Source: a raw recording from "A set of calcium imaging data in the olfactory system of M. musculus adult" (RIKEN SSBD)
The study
Two-photon GCaMP imaging in living adult mice at several stages of the olfactory system (sensory neuron cell bodies, their axon terminals in glomeruli, mitral/tufted cells), comparing activity during nasal airflow and during odors at several dilutions.

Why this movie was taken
It is one trial of a series that includes odor trials and increased-airflow trials; it was not chosen for what it shows and may be uneventful. This one is labelled amyl acetate 1:2000 (odor and dilution inferred from the file label). The strip crosses olfactory bulb glomeruli; the signal is thought to come from mitral/tufted cell dendrites (inferred). GCaMP variant not recorded. Artificial sniffing, one cycle per 0.6 s (inferred). Both panels show the same 509 x 24 µm strip, 0.66 µm per pixel, enlarged 3x. Top: fluorescence in gray. Bottom: dF/F against the mean of 36-41 s, blurred: black no change, red +30%, yellow +80%, white +150% or more, blue -25%, cyan -50%. 264 frames, 0.106 s apart, each the mean of 3 scans, from 36.0 to 63.9 s of a 70 s recording. Stimulus times are not recorded; onset near 43 s is inferred from sampled trials of the series, offset unknown. No motion or bleaching correction, so drift or focus change can appear as color.

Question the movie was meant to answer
Does glomerular calcium change during the odor trial, and if so where, when and in which direction, and does it follow the sniff cycle?

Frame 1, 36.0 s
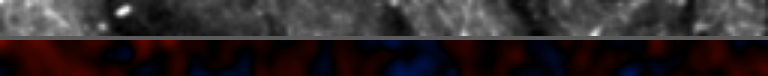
The strip crosses several olfactory bulb glomeruli, where sensory axons that share one odorant receptor release glutamate onto mitral and tufted cell dendrites. GCaMP probably fills those dendrites, so its brightness reports calcium entering through glutamate receptors and voltage-gated channels as the tufts depolarise. Periglomerular and short-axon interneurons are not identifiable here, but in other work they inhibit both the axon terminals and the dendrites, so an odor can push a glomerulus below its resting level as well as above it. Airflow alone can also drive sensory neurons, many of which respond to mechanical force, so each 0.6 s artificial sniff may impose a rhythm before any odor arrives. Amyl acetate will test which glomeruli depart from that background, and in which direction.

The system is now at rest, about 7 s before the inferred onset. Patches of textured neuropil, probably individual glomerular tufts, are separated by dim gaps that could be glomerular borders or vessels. One small, very bright body beside the first tuft may be a juxtaglomerular soma. Calcium sits close to the baseline mean, with only weak, patchy departures both ways; these could be sniff-coupled or spontaneous activity, or noise and slight movement, and a single frame cannot separate them.

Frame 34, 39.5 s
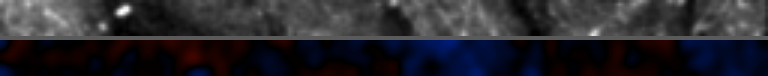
The bulb is still in its pre-odor state, but it isn't silent: each artificial sniff already drives some glomeruli. The first tuft gains and clears calcium once per sniff, peaking at 36.4, 37.1, 37.7, 38.2, 38.9 and 39.4 s with swings of about 5% to either side of its mean. The tuft just beyond the middle one follows the same rhythm at about 3-4%, slightly ahead of the first, and the last tuft follows more weakly and in nearly opposite phase. Airflow probably excites mechanosensitive sensory neurons, whose sensitivity varies between receptors in other work (PMC13116878). Tissue movement explains this poorly, because the rhythm stops at tuft borders, differs in phase between tufts, and is absent from the equally bright middle tuft.

The coarsely streaked middle tuft behaves differently: it has two bursts, near 36.6 and 38.3 s, of 8-10% across the tuft and about 15-25% in its strongest streaks, and sits about 5% low by 39.5 s. Dendrites of sister mitral/tufted cells share input and are electrically coupled in other work, so a burst could light the whole tuft together. It is probably spontaneous, as it doesn't recur every sniff. An odor effect must exceed both the rhythm and these bursts.

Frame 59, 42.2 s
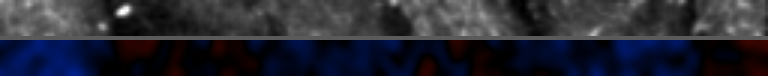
The bulb is still in its pre-odor state, and the sniff rhythm continues without a lasting departure in any tuft. The first tuft peaks at 40.0, 40.7, 41.3 and 41.8 s, and dips by 6-9% between, at 40.3, 40.9, 41.5 and 42.2 s. These regular swings, about one sniff apart, fit airflow-driven glutamate release followed by calcium clearance or periglomerular inhibition. A small focus shift is less likely, since the middle tuft doesn't share them. The dip at 42.2 s is simply the latest trough, so it is not evidence of odor suppression.

The last tuft again rises when the first one dips. At 40.3 s its beat is larger than usual, about 8% across the tuft, stops sharply at its border, and is nearly back by 40.7-40.9 s. A stronger burst of input on that sniff would fit. Its opposite phase could come from sensory input arriving at another part of the cycle, or from rhythmic inhibition; in other work tufted and mitral cells also prefer different sniff phases (PMC7378796).

The streaked middle tuft only recovers from its slight dip, reaching a faint rise near 41 s, and shows no sniff rhythm of its own.

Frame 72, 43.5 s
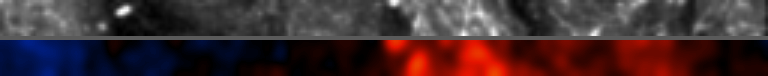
The odor response has probably begun: the streaked middle tuft and the tuft beyond it take up calcium together, within about 0.2 s. Both lie near or just below baseline until 43.3 s. By 43.5 s the middle tuft is up about 24% on average and 30-45% in its strongest streaks, and its neighbour about 12%, with patches near 15-20%. The streaks brighten in place without shifting, which favours calcium entry over a focus change. This rise exceeds the earlier single-tuft transients and comes just after the inferred onset, as expected if the first odor-laden sniff made sensory axons release glutamate onto these dendrites. A strong spontaneous or airflow-driven burst isn't excluded until later sniffs are seen.

The excitation is selective: the dim tufts before the middle one and the last tuft stay close to baseline for now. The first tuft does change, by failing to rise. It peaks on schedule at 42.5 and 43.0 s and dips at 43.3 s, but then stays about 8% low at 43.4-43.5 s, where every earlier cycle was already recovering. Lateral inhibition from the newly active glomeruli could hold it down, though one cut-short beat can't establish that.

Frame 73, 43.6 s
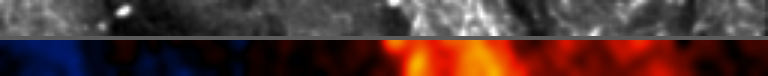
The middle tuft is still taking up calcium: within 0.1 s its mean signal nearly doubles, from about 24% to 46% above baseline, with roughly 50-70% in the strongest streaks and about 30% between them. This is well above any pre-odor transient, and the streaks brighten without moving, so dendritic depolarisation is now much more likely than a focus change. Continued glutamate release from the sensory axons probably drives it. Recurrent excitation among sister dendrites could add to it, and GCaMP's own lag also stretches the rise.

The small bright body at this tuft's near edge rises with it, to roughly 40%. It could be a juxtaglomerular cell, perhaps an external tufted cell, sharing the same input.

The neighbouring tuft gains less, from about 12% to 17%, so the two started together but now diverge, as expected if its receptor is less sensitive to amyl acetate or its inhibition is stronger. The first tuft is still about 6% below baseline at the moment its next sniff peak is due. It has therefore missed a beat that it made in every pre-odor cycle, which makes a brief inhibition at odor onset a serious possibility. Sniff coupling of the odor response itself is untested within one sniff.

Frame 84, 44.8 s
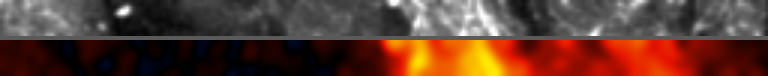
The amyl acetate response now outlasts a single sniff: the middle tuft climbs to about 80% above baseline in its strongest streaks by 44.1-44.3 s, dips to about 60% at 44.7 s and is rising again at 44.8 s. Repeated glutamate release, arriving before calcium has cleared, would hold it high like this. The small body at its edge follows it, supporting shared input.

The neighbouring tuft stays up and swells near 43.7, 44.2 and 44.8 s, reaching 25% on average and 30-40% in places. It kept the same spacing before the odor, so these swells are its sniff-driven input riding on a new, odor-driven rise.

The last tuft joins about 0.2-0.3 s after the others, from 43.7 s, reaches about 19% at 44.1 s and is fading by 44.8 s; weaker input or early inhibition could delay and shorten it.

The first tuft loses one sniff beat. Its peak due near 43.6 s never comes and it sinks to about 14% below baseline at 44.0 s, its deepest dip so far. It then resumes, with peaks at 44.3 and 44.8 s. Brief lateral inhibition from the active glomeruli would fit. A momentary drop in airflow as the valve switched could also do it, but the neighbour's swells stay on schedule, which argues against that.

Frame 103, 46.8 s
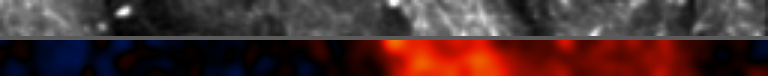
The two main responders now diverge: the middle tuft loses calcium while its neighbour is still building. In the middle tuft, the strongest streaks fall from about 80% to 45% above baseline over 2 s, with renewed humps near 44.9, 45.5 and 46.1 s. Sensory neuron adaptation or periglomerular inhibition of the axon terminals could reduce glutamate release this way. Odor offset can't be excluded, but simple clearance after the input stopped would probably bring calcium down further by now. The small edge body declines less and ends about level with the tuft.

The neighbour's successive peaks rise from about 26% at 44.8 s to 28% at 45.4 s and 29% at 46.0 s, and only then drop to 23% at 46.6 s. A weaker input that adapts more slowly could explain its later maximum. Its swings follow the sniff, but they are no larger than before the odor, so the odor adds a slow elevation more than a stronger beat. The last tuft falls back, with a second small hump near 45.7 s, and is near baseline by 46.6 s, so its response was brief.

The first tuft beats normally, peaking near baseline at 45.4, 46.1 and 46.6 s and dipping by about 9% between. The missed beat at onset therefore didn't become lasting suppression.

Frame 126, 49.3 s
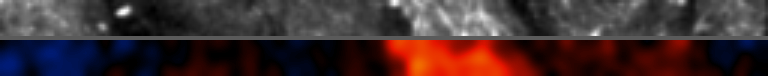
The amyl acetate response has split: the middle tuft stops declining and holds a fluctuating plateau, while its neighbour keeps losing calcium. The middle tuft's strongest streaks lie at about 35% at 47.0-47.1 s and again at 47.7 s, reach 50-55% at 48.1-48.5 s, drop at 48.8 s and recover to the same level at 49.0 s. These recoveries come about a sniff apart. This tuft had no sniff rhythm before the odor, so each one probably reports renewed odor-driven glutamate release, and pure clearance after odor offset is unlikely. Adaptation or presynaptic inhibition has probably settled at a level that still allows release.

The neighbour's peaks fall from about 22% at 47.1 s to 15-18% at 47.9-48.9 s. Its low of about 6% at 49.3 s is a trough, not the end of its response. At 48.1 s it is low while the middle tuft is high, so the two aren't in step.

The first tuft keeps beating, back near baseline at 47.2, 47.9, 48.5 and 49.0 s. The last tuft has returned to baseline but not to its earlier behaviour: its opposite-phase sniff rhythm is hardly visible. Inhibition recruited by the odor could be damping it, or its sensory input could have adapted.

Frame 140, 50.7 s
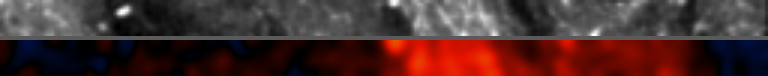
The odor-driven input persists in both responding tufts, but their calcium levels are converging slightly. The middle tuft's strongest streaks return to 50-60% above baseline at 49.7-49.8 s, then reach only about 45% at 50.2 s and lie near 35% at 50.6-50.7 s. Its plateau is therefore eroding slowly, probably through continuing receptor adaptation or inhibition of glutamate release. The edge body stays raised with it.

The neighbouring tuft still beats with the sniff on a small remaining elevation: it peaks at about 12% at 49.5 s, 10% at 50.2 s and 15% at 50.7 s, and falls to 3-4% at 49.9 and 50.4 s. Two of these peaks come when the middle tuft is low, so the tufts respond with different delays within the cycle.

The first tuft dips at 49.4, 50.0 and 50.5 s and recovers to about baseline between, as it did before the odor, which fits airflow-locked activity and not lasting suppression. The last tuft stays within a few percent of baseline and remains almost flat, without the rhythm it had before the odor. Input to that glomerulus, or the dendrites' response to it, is therefore still altered although its mean calcium looks unresponsive.

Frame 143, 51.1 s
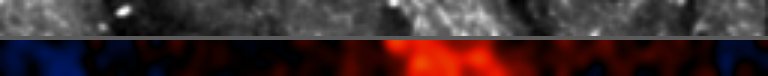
Within a single sniff, the neighbouring tuft loses most of its calcium signal while the middle tuft keeps its own. The neighbour holds near 15% above baseline until 50.9 s, then falls to about 5% by 51.1 s. The middle tuft's strongest streaks, and the edge body with them, rise slightly to about 40-45% at 50.9 s and are still near 35-40% at 51.1 s. Brief glutamate release followed by rapid clearance would suit the neighbour, whereas the middle tuft probably receives stronger or longer input.

The first tuft falls too, from about baseline at 50.9 s to roughly 5% below at 51.1 s, slightly behind the neighbour. Both tufts made swings of this size with every sniff before the odor, so airflow-driven input can account for them, and the neighbour's beat alone is not evidence for renewed odor input. Sharing isn't complete, since at 50.7 s the neighbour is already at its peak while the first tuft is still rising; that difference in timing fits separate sensory inputs better than a focus change. The middle tuft's sustained elevation remains the secure odor response.

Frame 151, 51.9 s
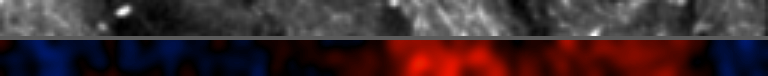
Within one sniff cycle, calcium rises and falls in all three tufts, but with different timing. The middle tuft's strongest streaks are low near 51.2-51.3 s, recover to about 40% above baseline at 51.5-51.6 s, then fall to about 30% by 51.8-51.9 s. The first tuft bottoms at 51.2 and 51.8 s, returning close to baseline at 51.4 s. That 0.6 s spacing matches the sniff.

The neighbouring tuft turns earliest: it is lowest at 51.1 and 51.6 s and already rising while the other two are low, reaching about 12% across the tuft at 51.9 s. Movement of the tissue would shift the tufts together, so this order fits separate inputs, the neighbour's with the shortest delay. It already ran slightly ahead of the first tuft before the odor, so the delay may belong to its sensory input and not to amyl acetate. The middle tuft is different, since it did not follow the sniff until the odor came; its beat probably does report odor-driven glutamate release.

The edge body slips to roughly 15% along with the middle tuft. The last tuft stays near baseline and lacks its pre-odor rhythm.

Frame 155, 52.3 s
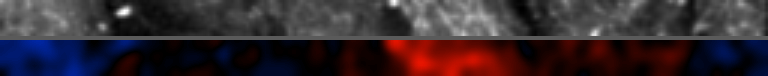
Over most of one sniff cycle, the middle tuft keeps its odor-evoked calcium while the first tuft and the neighbour both lose signal. The middle tuft stays around 20% above baseline on average and near 30% in its strongest streaks, with hardly any beat on this sniff, so its glutamate input varies from cycle to cycle but hasn't stopped. The edge body climbs from roughly 15% to 20-25%.

The neighbour falls from about 10-12% at 51.9-52.0 s to about 3% by 52.2 s, one sniff after its low at 51.6 s. The first tuft returns near baseline at 52.0-52.1 s, then drops to about 10% below by 52.3 s. Its dips therefore still recur with the sniff, and the neighbour's low again comes about a frame earlier, which supports different timing within the cycle. Airflow-locked input alternating with calcium clearance or inhibition can explain the first tuft. Because it dipped this way before the odor, odor suppression isn't shown at this stage.

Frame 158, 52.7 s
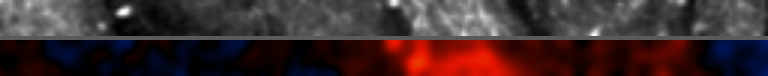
The middle tuft renews its calcium with another sniff: its strongest parts ease to roughly 25% above baseline at 52.4 s, then climb to about 33% by 52.7 s. With lows near 51.2, 51.8 and 52.4 s, three cycles now match the 0.6 s sniff, so repeated odor-driven glutamate release probably still sustains the response. The edge body dips below 20% and recovers too, supporting shared input.

The neighbour rises earlier, reaching about 8-9% by 52.4-52.5 s while the middle tuft is at its low, then eases slightly as the middle tuft climbs. This strengthens the case for a shorter delay in the neighbour.

The first tuft stays about 10% low until 52.4 s, then returns to baseline by 52.7 s, about a tenth of a second before the middle tuft finishes rising. That quick recovery again argues against lasting odor suppression and continues the sniff-locked activity seen before the odor. The last tuft stays a few percent low and without a beat, so it doesn't share the movement of signal in the other three, which makes a focus shift across the strip unlikely.

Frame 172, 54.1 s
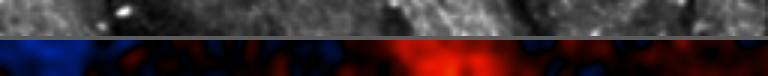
The middle tuft gets a fresh surge of odor-evoked calcium and then loses it again. Its strongest spots climb from about 35% to 45-50% above baseline at 53.4-53.6 s, then fall to about 30% by 53.9 s and stay near there. The streaks hold position, so a larger burst of glutamate release probably drives the surge, and continuing amyl acetate input still best explains the plateau. The edge body weakens by 54.1 s.

The surge doesn't break the sniff rhythm so much as distort it: peaks come at 52.9 and 53.4 s, with only a faint one near 54.0 s, so successive sniffs deliver unequal amounts of input and the timing slips by 0.1-0.2 s. The first tuft is steadier: it dips by about 10% at 53.0, 53.6 and 54.1 s and returns to baseline between. The middle tuft's broad peak outlasts the first tuft's and is still high when that tuft dips at 53.6 s, as expected if its odor-driven release lasts longer within the cycle.

The neighbour drops to near baseline at 52.9 s, recovers to about 10% at 53.2 s, before the middle tuft peaks, then beats more weakly; its odor-driven elevation is now marginal. The last tuft stays near baseline, almost without a beat.

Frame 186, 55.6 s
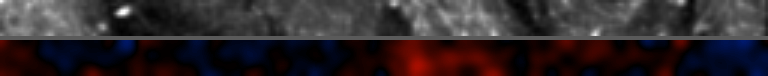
The middle tuft now loses calcium abruptly, perhaps because its odor-driven input has stopped or failed for a sniff. It first gets another burst, its strongest spots reaching 40-45% above baseline at 55.1 s, then falls to about 30% by 55.4 s. By 55.6 s most of it is only 10-20% up, the lowest since the response began. The streaks dim in place and the edge body, which had recovered after 54.1 s, falls too, so shared glutamate input probably dropped while calcium cleared. This comes about 12 s after the inferred onset, so odor offset is possible, but a deep trough between sniffs isn't excluded until the next cycle.

The last tuft also sinks to about 10% below baseline, hinting at a partial focus change. However, the first tuft rises to baseline or slightly above, which argues against a uniform shift. Its earlier lows at 54.1, 54.7 and 55.4 s stay near the sniff period. The neighbour only flickers between baseline and about 10%.

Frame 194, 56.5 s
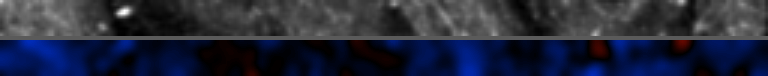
The amyl acetate response has probably ended: the middle tuft clears its remaining calcium and isn't driven up again by the next sniff. It falls from about 10-20% above baseline at 55.6 s to roughly baseline by 55.9 s, and stays at or below baseline to 56.5 s, more than one sniff cycle. The edge body loses its elevation too, as expected if shared glutamate input stopped. Odor offset fits best, around 55.1-55.5 s, though the valve time is unknown. Such fast clearance also supports the idea that the long plateau needed renewed input.

Parts of the middle tuft now sit about 10-15% below baseline. Post-odor inhibition is possible, but the last tuft is mildly low as well, so bleaching or a small focus change could contribute.

The first tuft dips at 55.9-56.0 and 56.5 s, partly recovering between. Its near-sniff rhythm outlives the odor response, favouring airflow-locked activity or movement over odor suppression. The neighbour keeps only scattered flicker around baseline.

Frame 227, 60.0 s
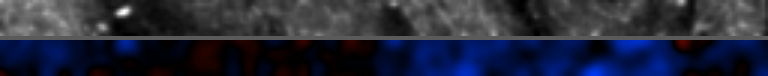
The bulb settles into its post-odor state: no sniff in these 3.5 s visibly reignites the middle tuft, so the amyl acetate input has very probably ended. Its streaks stay roughly 5-10% below the pre-odor mean without a sniff rhythm, and the edge body shows no renewed rise.

Sniff-driven activity itself continues. The first tuft peaks every 0.6 s, at 56.8, 57.4, 58.1, 58.6, 59.2 and 59.9 s, swinging between about 1-4% and 10-12% below baseline, so it is airflow-driven activity on a slightly lowered mean. The last tuft regains a weak beat in opposite phase to the first, visible by about 59 s, as it had before the odor. Its near-flat calcium during the response was therefore reversible, as expected if odor-recruited inhibition had damped it.

The neighbouring tuft sinks to about 8% below baseline by 58.3 s, with patches near 15-20%, and its beat shrinks to about 1%. Lingering periglomerular inhibition or after-hyperpolarisation of the dendrites could lower both. Bleaching could contribute, but the dim neuropil before the middle tuft stays near baseline. Sideways drift is unlikely because the structures hold position; a slow focus change isn't excluded.

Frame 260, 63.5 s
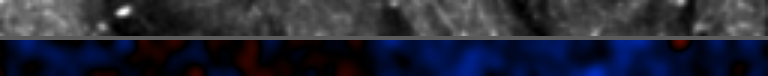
The bulb stays in its post-odor state, with no new response in either responding tuft. The middle tuft remains about 5-10% below its pre-odor mean, and the edge body shows no renewed rise. Some 8 s after the inferred offset, this fits a plateau that depended on amyl acetate, since continuing sniffs alone do not bring it back, though valve times are unrecorded.

The neighbour's deficit doesn't recover: it holds at 8-10% on average, most strongly beside its small bright structure, with little sniff rhythm left. Synaptic inhibition or after-hyperpolarisation would probably fade over this time, so bleaching, a small focus change or a lasting fall in resting calcium now looks likelier than lingering suppression by the odor.

The first tuft keeps its sniff rhythm, peaking at 60.4, 61.0, 61.7, 62.2, 62.8 and 63.5 s and dipping to 10-14% below baseline between. Airflow therefore still drives it, and the slight lowering of its mean is separate from the rhythm. The last tuft beats in the opposite phase, its peaks coming when the first tuft is low and growing to about 4% at 63.2 s, so its airflow-driven activity has recovered further.

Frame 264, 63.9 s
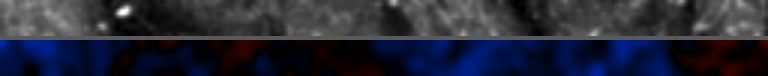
The bulb is back to sniff-driven activity without the odor response. The last tuft takes up calcium from baseline at 63.6 s to about 7% above it at 63.7-63.8 s, up to 14% in places, and is already falling at 63.9 s. The rise fills the tuft and stops sharply at its border. It comes one sniff after the smaller beat at 63.2 s and in the same phase, with the first tuft low, so it is a strong sniff-locked beat more than an isolated event, like the large one at 40.3 s. Airflow-driven glutamate release probably depolarised its dendrites. This tuft can therefore still be excited, so its weak odor response wasn't a failure of the tuft itself.

The first tuft dips to about 11% low at 63.7-63.8 s and eases by 63.9 s, as it does on every sniff. The alternation of these two tufts could reflect different arrival times of their inputs or rhythmic inhibition.

The middle tuft and its neighbour stay low and unresponsive. Sniffing continues and still moves calcium in the other tufts, so the 12 s plateau probably needed amyl acetate as well as airflow.

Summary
In each glomerulus, sensory axons release glutamate onto mitral/tufted dendrites, whose depolarisation admits the calcium that GCaMP probably reports here. Before the odor, artificial sniffing already drove the first tuft, the middle tuft's neighbour and, in opposite phase, the last tuft; the streaked middle tuft showed only occasional bursts. At 43.4-43.5 s the middle tuft and its neighbour took up calcium together, probably as amyl acetate arrived, while the first tuft missed one beat. The middle tuft reached about 80% above baseline in its strongest streaks by 44.1-44.3 s, then settled on a slowly eroding, sniff-modulated plateau, as expected if adaptation or presynaptic inhibition reduced but did not stop release. Its neighbour kept building until 46.0 s and faded to marginal levels by 54 s. The last tuft rose briefly (43.7 to about 46.5 s), then stayed almost flat. The middle tuft fell abruptly at 55.4-55.9 s, probably at odor offset, and the last tuft's rhythm returned.

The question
Yes. Calcium rises in the middle tuft from 43.4 s to about 55.5 s, with smaller rises in its neighbour and the last tuft. Odor is the likely cause: the increased-airflow trial of the same strip strongly excites the first and last tufts and lifts the middle one by only about 30% at its peak, half its mean rise here, without the high plateau. Both responses end near 55.2-55.5 s, but valve times are unrecorded. One brief decrease coincides with onset: the first tuft skips the peak due at 43.6 s and sinks to -14% at 44.0 s, the only skipped peak in 28 s; it is one event in one trial. The late deficits are not odor-specific, as the same patches stay low after airflow. Activity does follow the sniff. The first tuft swings about 5% to either side of its mean each 0.6 s throughout, the neighbour 3-4% before and during odor, and the middle tuft only during odor, with cycle-to-cycle jitter. Different phases and sharp borders argue against movement.

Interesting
1. The responding tufts differ in duration as well as size: sustained, fading and brief. Receptor affinity, adaptation or local inhibition could set this. I am confident of the difference, not its cause. Imaging axon terminals and dendrites together across dilutions, with GABA-B receptors blocked, would separate them.

2. Each tuft has its own place in the sniff cycle. The neighbour leads the first tuft by about 0.1 s, already at rest, and usually leads the middle tuft by 0.15-0.25 s during odor. I am fairly sure of the order; the size is limited by 0.1 s frames. Faster imaging aligned to recorded airflow would test whether it is set by sensory input.

3. The odor changes rhythm as well as level. The last tuft's opposite-phase beat drops from about 2.6% to 0.5% during odor and returns afterwards, yet persists during increased airflow. Odor-recruited inhibition could explain this and the first tuft's missed beat. Confidence in the cause is low; repeated trials with inhibition blocked would test it.

